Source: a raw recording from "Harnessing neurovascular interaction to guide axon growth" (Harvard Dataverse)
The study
The authors grow microvessels from human brain endothelial cells (hCMEC/D3, unlabelled) and GFP-labelled human brain vascular pericytes in a collagen/hyaluronan hydrogel inside a microfluidic device, as part of work on blood vessels and nerve cells. No neurons or axons are described in this assay.

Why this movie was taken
It is one of many stage positions recorded for a barrier assay, with or without thrombin. 4-kDa FITC-dextran is perfused through the gel, outside the vessels; this file is read as a gel grown without flow, perfused at 1 µL/min, with no thrombin named; day 5 according to the paper. It is a single confocal plane, with GFP and dextran sharing one 488 nm channel (grey): GFP cells are bright, dextran is diffuse, and anything that excludes dye would look dark against it. 61 frames, 59.9 s apart, 0 to 59.9 min; time 0 is frame 1 and perfusion onset is unrecorded. 0.82 µm/pixel; smoothed and shrunk, fixed contrast, gamma 0.7. Not registered, so drift can move cells or take them out of the plane; abrupt view changes at frames 56 and 57 are treated as imaging artefacts. A field need not contain a lumen.

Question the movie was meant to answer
How does fluorescence inside and outside any microvessel lumens change over time during dextran perfusion?

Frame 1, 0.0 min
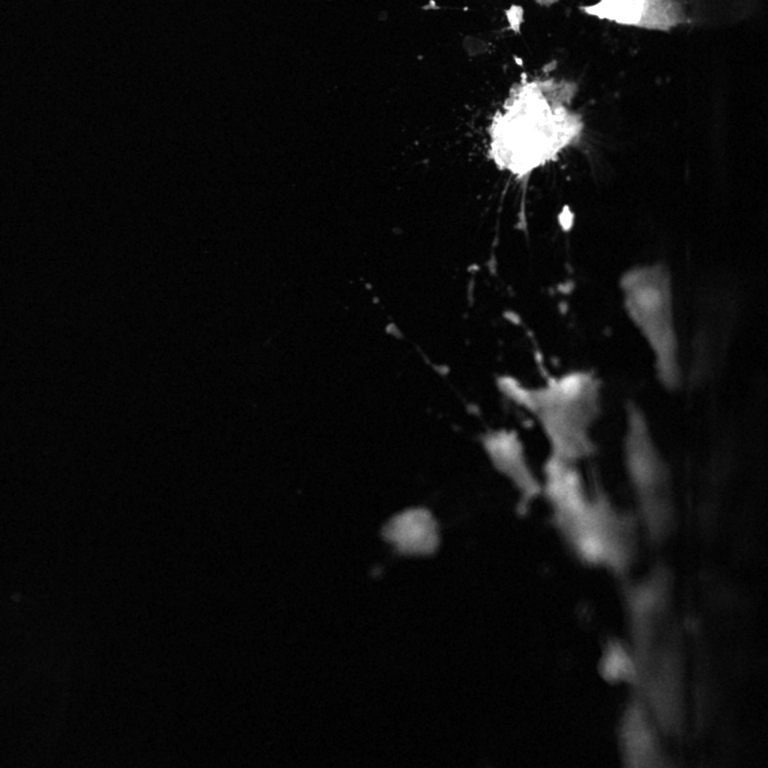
The GFP-labelled pericytes are the only cells visible here, embedded in a collagen/hyaluronan gel they share with unlabelled brain endothelial cells. In brain capillaries, pericytes wrap endothelial tubes and help them tighten their junctions and limit transcytosis, so that small solutes cross slowly. The experiment tests that barrier from the outside in: 4-kDa dextran, small enough to spread readily through a hydrated gel, is perfused around the vessels. A sealed lumen should stay dark against filling gel, while a leaky one should brighten with it.

At this moment the gel holds little or no detectable dextran, since the space between cells is near black, and without that contrast neither endothelium nor lumen can be identified. The pericytes differ in form. Several are elongated and lined up in a column, probably following a vessel, a gel boundary or a device wall. One very bright cell or cluster sends out fine radial processes, and one is compact and isolated. Thin beaded strands run from some cells into the gel; these could be exploratory protrusions, retraction fibres left by moving cells, or fragmenting processes of stressed cells. A single frame cannot separate these, nor show that any pericyte is touching endothelium.

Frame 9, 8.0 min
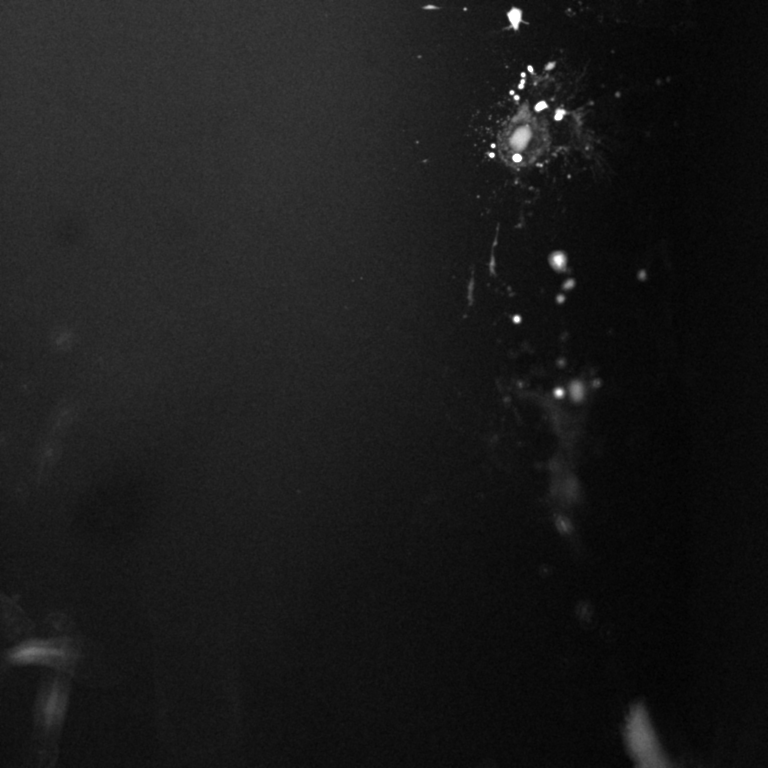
The pericytes lose most of their cytoplasmic GFP abruptly: they look unchanged to 2 min, the brightest cell collapses by 3 min, and most of the column is lost by 4 min, too fast for protein turnover or ordinary bleaching. The likeliest cause is rupture of the plasma membrane, letting soluble GFP escape. A faint haze surrounds the brightest cell at 3 min, just as it dims, and is mostly gone a minute later, as expected of released GFP diffusing away. What remains is a faint body around a compact, probably nuclear, GFP pool, still bright but falling at 8 min, while small bright spheres nearby persist, perhaps sealed blebs. Fine fragments stay sharp and in place, so defocus alone is a poor explanation here.

Elsewhere the loss is less certain. The isolated pericyte and the cells nearest the straight border leave no residue, so they may have detached, and lower-left pericytes come into focus from 2 min, so the optics shifted too. Dextran first becomes detectable at 3 to 4 min, highest at upper left. A surge of fluid or a passing bubble, which can damage cells in microchannels (PMC6632054), might have ruptured the cells, but this is a guess. Several beaded strands vanish or break up, favouring fragmentation over exploration. No lumen can be identified, and pericyte damage would compromise any barrier reading here.

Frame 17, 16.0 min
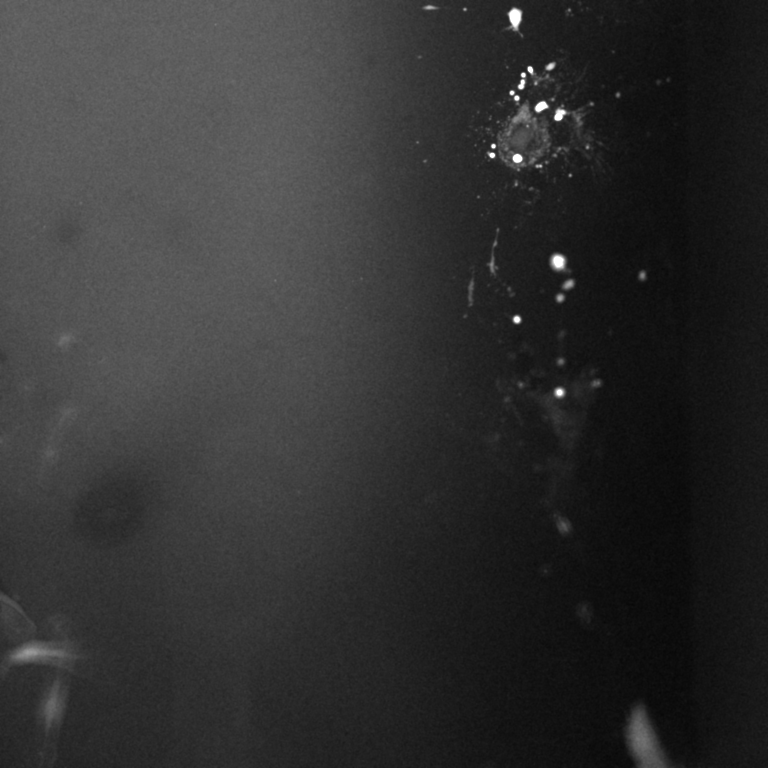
The brightest damaged pericyte keeps draining its nuclear GFP, losing about four-fifths of the pool between 8 and 16 min in a smooth decline with a half-time of roughly 3 to 5 min. By 16 min the nucleus is barely brighter than the faint granular body around it. A smaller GFP pool in the column below fades by about 15 min. No sudden step marks failure of the nuclear envelope, so leakage through nuclear pores into an already ruptured cytoplasm is enough to explain it; simulations have GFP crossing these pores unaided (PMC9437005). The small spheres stay bright, fitting sealed blebs and arguing against bleaching.

Dextran climbs steadily on the left and falls away over a gradient about 200 µm wide that runs across the pericyte column, with a slow rise already beyond it, so spread is slow rather than blocked. The lysed cells lie on the dextran-poor side, so the dye solution itself is an unlikely killer, although this does not exclude a brief mechanical surge. Elongated cells at lower left hold GFP and sharpen as they come into focus.

An oval dark patch at lower left stays about 30% darker than its surroundings while both brighten. It could be a dye-excluding lumen or cell mass, but out-of-plane dextran light prevents reading that as leak.

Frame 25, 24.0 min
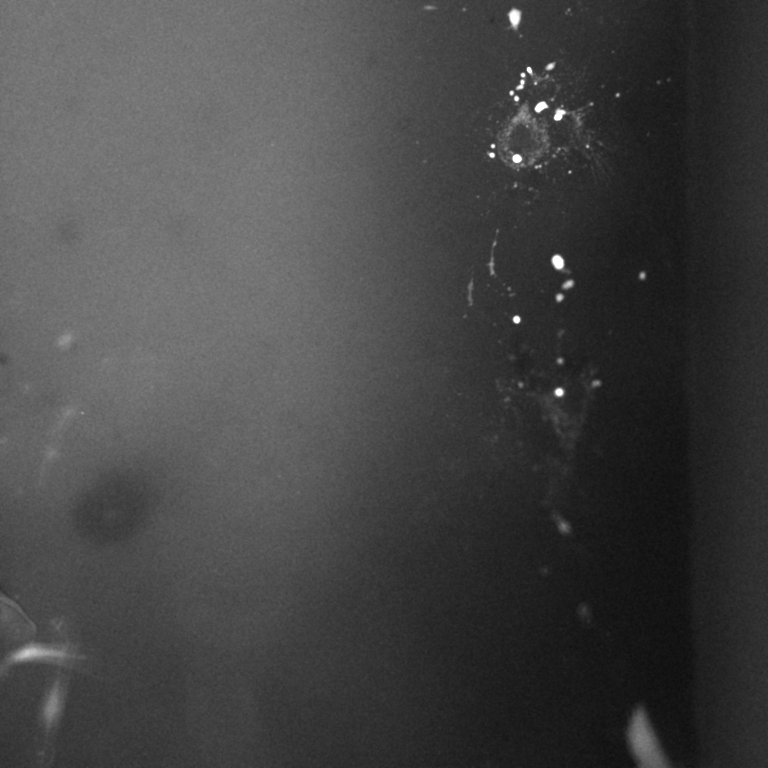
Dextran keeps loading the gel faster than it clears, brightening the left side steadily and now also raising the signal around the pericyte column. The transition remains broad and graded, as slow spread would give, with out-of-plane light probably contributing. A strip beyond a straight, sharp border farther right also brightens, probably a separate device compartment or wall.

The ruptured pericytes are now residues. The upper cell's nucleus has lost its last excess GFP by about 22 min and looks emptier than the granular body around it, and the lower cell's faint, even fill gives way to a granular outline, fitting loss of its last soluble GFP, with material trapped in membranes or organelles left behind. The bright spheres persist, so they probably remain sealed.

The oval patch stays about 30% darker than its surroundings while both brighten, consistent with dye exclusion but neither identifying a lumen nor measuring leak. The elongated cells at lower left still hold GFP and go on sharpening, a sign of slow focus drift.

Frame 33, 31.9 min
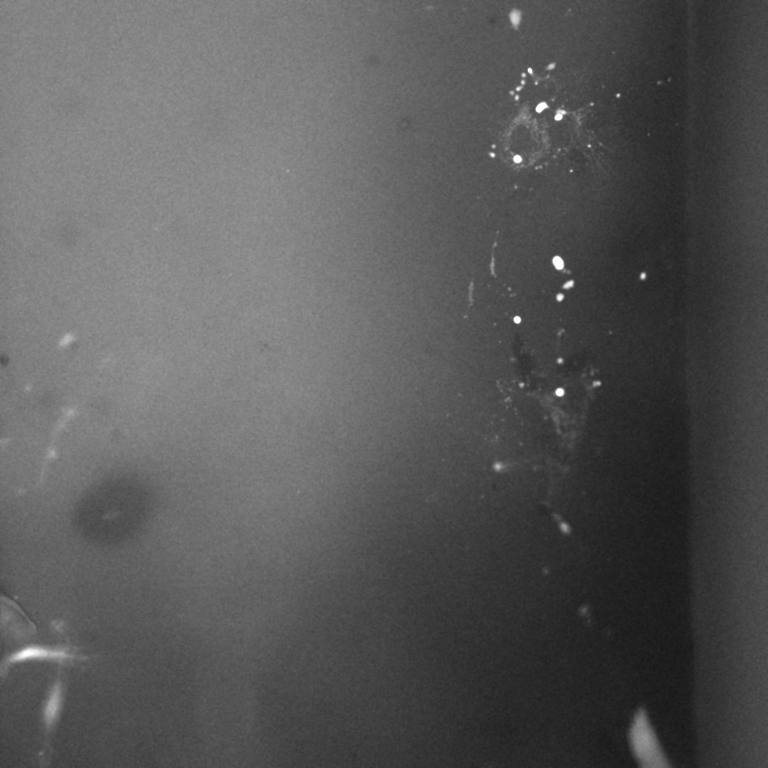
Dextran is now spreading past the dead pericytes: the space around the upper residue and on its far side has brightened, while the lower area beside the straight border stays poorest in dye. This fits slow, graded spread from the upper left, though out-of-plane light may add to it. Isolated specks that each appear for a single frame in the dye-rich area at 25 to 27 min hint that part of this space is fluid. The rising dye also brings out small dark patches beside the lower residue. They could be unlabelled cells or matrix that exclude dextran, but none forms a traceable lumen.

Near that residue, a GFP-bright tip with a faint trailing strand appears at about 25 min and sharpens, shifting about 35 µm toward the residue by 30 min while neighbouring spheres hold position. Some neighbours sharpen as well, so slow focus drift contributes; an oblique strand crossing the plane would seem to move in this way, but a surviving protrusion or loose fragment may really be moving. The residues show no recovery of soluble GFP, and most spheres stay bright. The oval patch still excludes dye, with a small bright centre now clearer, so it remains unidentified.

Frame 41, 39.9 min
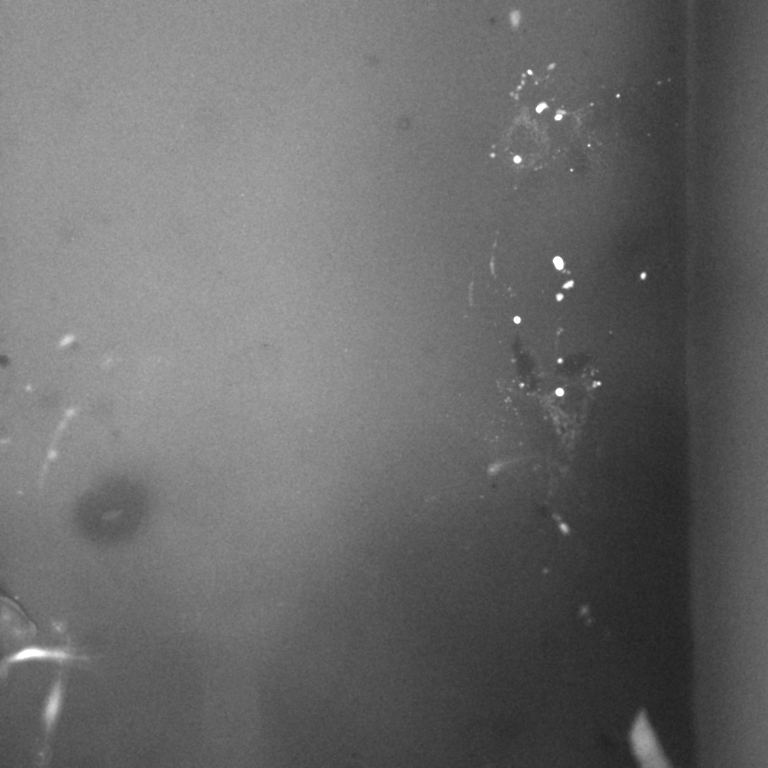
Dextran keeps advancing past the dead pericytes, brightening the space around both residues and toward the straight border, while the lower area beside that border stays poorest in dye. The rising dye now serves as a rough test of membrane integrity. The upper residue's emptied nucleus tracks the surrounding signal to within about 5%, as expected if 4-kDa dextran enters a ruptured cell, though light from above and below the plane could also mask it. The clearest dark patch beside the lower residue instead stays 25 to 30% darker than its surroundings as both brighten, so it may be an intact unlabelled cell, possibly endothelial, but nothing there outlines a lumen.

The GFP-bright tip below them holds its place to within a few micrometres but broadens, and its strand becomes a longer arc, mostly by about 36 min, while neighbouring spheres stay sharp and fixed. A strand tethered near the residue and bending slowly through the plane would look like this, whether it is a living protrusion or a fragment.

The oval patch still excludes dye, and the lower-left pericytes retain GFP.

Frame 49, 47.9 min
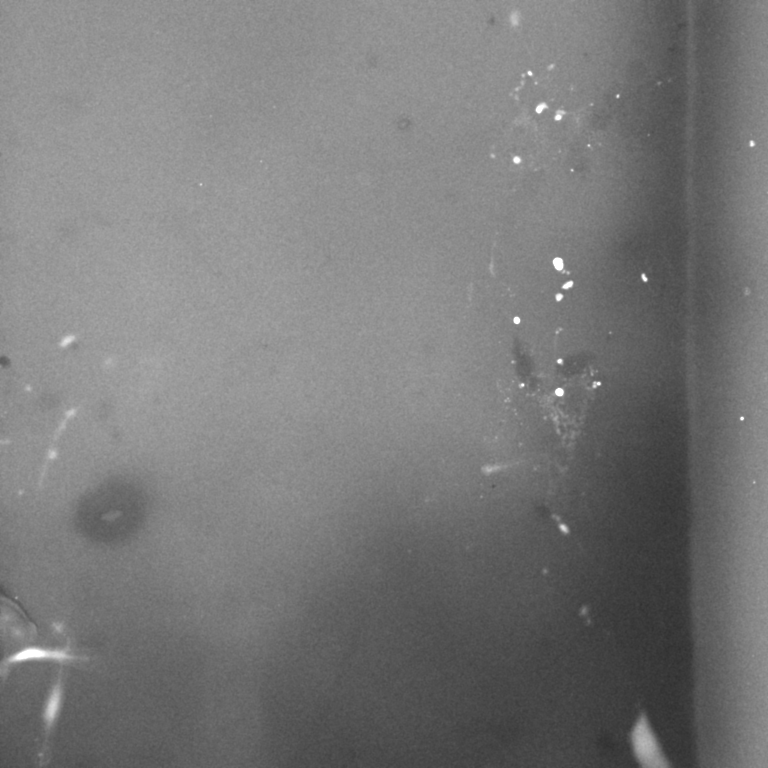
Dextran on the border side rises in a surge: after slow filling, signal around the upper residue and beyond the straight border speeds up from about 46 min and jumps roughly 14% between 46.9 and 47.9 min near the border, while the left side stays level. Diffusion through gel should not speed up like this, so a pulse of fluid probably carried in fresh dye. Several small particles appear in the strip beyond the border at 47.9 min, supporting a fluid-filled channel, though their origin is unknown. The lower area beside the border remains poorest in dye.

The GFP-bright tip swings about 17 µm out of line at 45.9 min and is nearly back a minute later, its arc straightening while adjacent spheres hold still. So brief a swing fits a tethered strand pushed by moving fluid, and does not show that it is alive.

The upper residue's nuclear outline fades gradually and almost vanishes at 47.9 min. Adjacent spheres keep their size and sharpness, so the jump in dye around the granular material, rather than a focus shift, probably hides it. The clearest patch beside the lower residue still excludes dye. The oval patch stays dark, its bright centre clearer, and no lumen can be identified.

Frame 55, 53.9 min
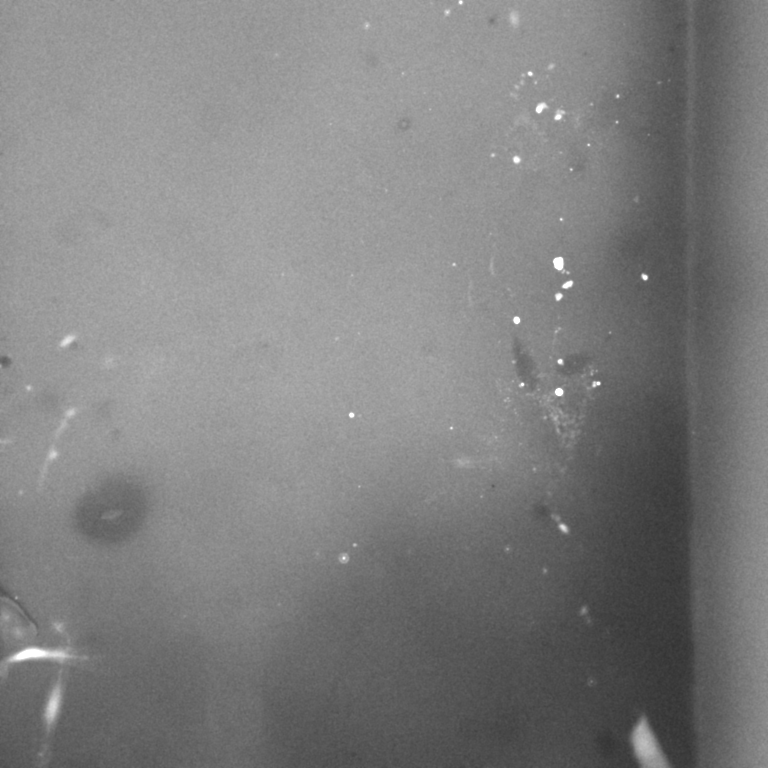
Small bright particles arrive across the broad dextran-rich area left of the dead pericytes from 48.9 min, about a minute after similar ones appeared in the strip beyond the straight border. Almost none can be matched from one minute to the next, which fits fast transport through liquid; a gel should trap particles this large. This area may therefore include open fluid or a fluid layer over the gel, where flow as well as diffusion would deliver dextran. The particles could be dye aggregates, debris or shed cell fragments, but the spheres beside the residues stay put, so these are not their obvious source.

The surge of dextran around the residues levels off by about 51 min, the left side rises again by roughly 5%, and the lower area beside the border remains poorest in dye. The GFP-bright tip slides about 20 µm farther left, mostly between 50 and 52 min, then fades by 53.9 min, probably leaving the plane; a strand or fragment tugged by flow now seems plausible. The oval still stays about 30% darker than its surroundings and the clearest patch beside the lower residue still excludes dye, but no lumen is identifiable.

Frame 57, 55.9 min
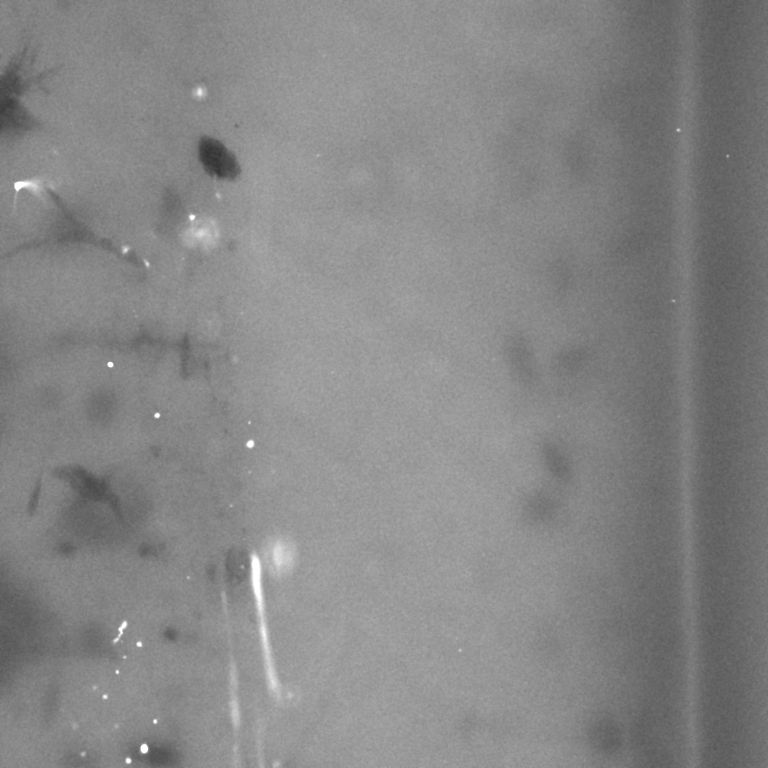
Nothing here shows that the cells or the dye changed between 53.9 and 55.9 min. The view probably jumped to another depth, because the straight border and blurred versions of the dye-excluding patches keep their places while the residues and spheres vanish together. The missing pericyte debris is therefore not clearance.

The new plane shows unlabelled cells more clearly: a compact body, a spiky cell and a thin-armed cell exclude dextran on the left. They are probably endothelial cells or GFP-poor pericytes with membranes still tight to dye. Elongated GFP-bright processes run along a faint line where the cell-rich region meets smooth, dye-rich space. At 54.9 min, the mixed view includes bands where the cell-rich side is about half as bright as the smooth side or less, ending at a straight edge parallel to this line but 30 to 40 µm farther toward the smooth space. The bands probably come from other depths, so this may be a sloping gel edge beside open fluid, although a solid device wall would also look dark.

The dye-poor lower area is absent here, so dextran probably varies with depth and this brightening is not uptake. A diffuse dark area remains at the oval's position, crossed by a curved unlabelled cell, but no lumen can be traced.

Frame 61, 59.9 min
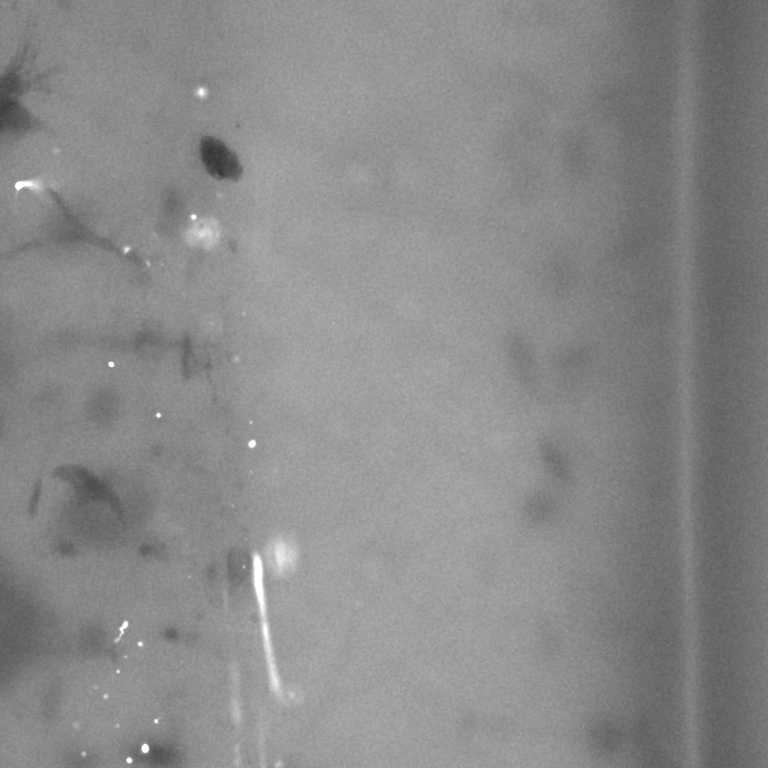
Dextran is close to steady in this plane, rising only about 3% in four minutes, and the cells hold their state: the compact body stays at about a quarter of the brightness of the dye-rich space, and the spiky cell and thin-armed cell also keep their contrast. A 4-kDa tracer should enter a ruptured cell within minutes, so their membranes are probably intact, although this does not prove they are healthy. The elongated GFP-bright process also keeps its signal, so the early pericyte lysis was not universal. A fainter process beside it softens gradually while the bright one sharpens slightly; slight focus drift explains this better than retraction, and the thin-armed cell keeps its outline.

Particles on the cell-rich side stay in place, while the few in the smooth, dye-rich space each appear in a single frame. This supports the faint line as a boundary between gel and moving fluid.

No endothelium-lined lumen can be traced, so this field records dextran loading around cells and cannot measure vessel barrier leak.

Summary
Pericytes share a hydrogel with unlabelled brain endothelial cells. In brain capillaries, they support the endothelial barrier; here, 4-kDa dextran outside the cells tests for such a barrier. Most in-focus pericytes lost their GFP between 2 and 4 min, as dextran first appeared. A brief haze around the brightest cell at 3 min fits GFP escaping through a ruptured membrane. Its nuclear GFP pool then drained smoothly and was gone by about 22 min, leaving a granular residue with bright spheres. Detachment or focus shifts may explain some other losses. Pericytes at lower left, and one near the straight border, kept GFP to 53.9 min, so damage was uneven.

Dextran rose first at upper left and spread past the residues by about 32 min over a broad gradient, then surged on the border side at about 46 to 50 min, while the lower area near the border lagged. Some unlabelled bodies stayed dark, probably behind intact membranes. A brief swing of a GFP-bright strand at 45.9 min and drifting particles at about 48 to 54 min suggest moving fluid. From 54.9 to 55.9 min the view moved to another plane, where dextran was nearly steady to 59.9 min.

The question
The movie answers this partly. Outside the cells, fluorescence climbs from near black at 0 min to a broad, uneven signal at 16 min and spreads toward the border by 39.9 min. The left side is then nearly level, while the border side jumps at about 46 to 50 min before flattening by 53.9 min. These values mix gel and probably fluid, with out-of-plane light added, so they give no clean diffusion rate. Frames from 55.9 to 59.9 min show a near-steady second plane and cannot extend the earlier curve.

Inside lumens, there is no answer. The oval dark patch brightens only in proportion to its surroundings, staying about 30% darker from 8 to 53.9 min, so it gives no sign of filling; without an endothelial outline it cannot be called a lumen, and barrier leak cannot be measured.

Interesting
First, the brightest pericyte seems to empty in two phases, cytoplasm within 4 min and nucleus by about 22 min, while small spheres stay bright. This could mean plasma membrane rupture, slow leakage through nuclear pores and resealed blebs. I am fairly confident of the rupture, less of the later steps and of the cause. GFP cells in another field, apparently of the same device, survived dye arrival, so a local surge of fluid or a bubble is a better guess than the dye itself. Propidium iodide, a nuclear envelope marker and annexin V, with and without perfusion, would test order and cause.

Second, the oval patch excludes dye around a small bright centre. It could be a cell cluster, a GFP-bright process inside one, or a vessel cut across with dye inside. I cannot choose between them. Z-stacks with CD31 staining and a red dextran separate from GFP would.

Third, unlabelled spiky and thin-armed cells exclude dextran at 55.9 to 59.9 min, after many pericytes had lost GFP. Intact membranes are likely, but greater resistance is only a guess, because these cells were not in view earlier. Cell-type staining and a viability dye throughout perfusion would test it.

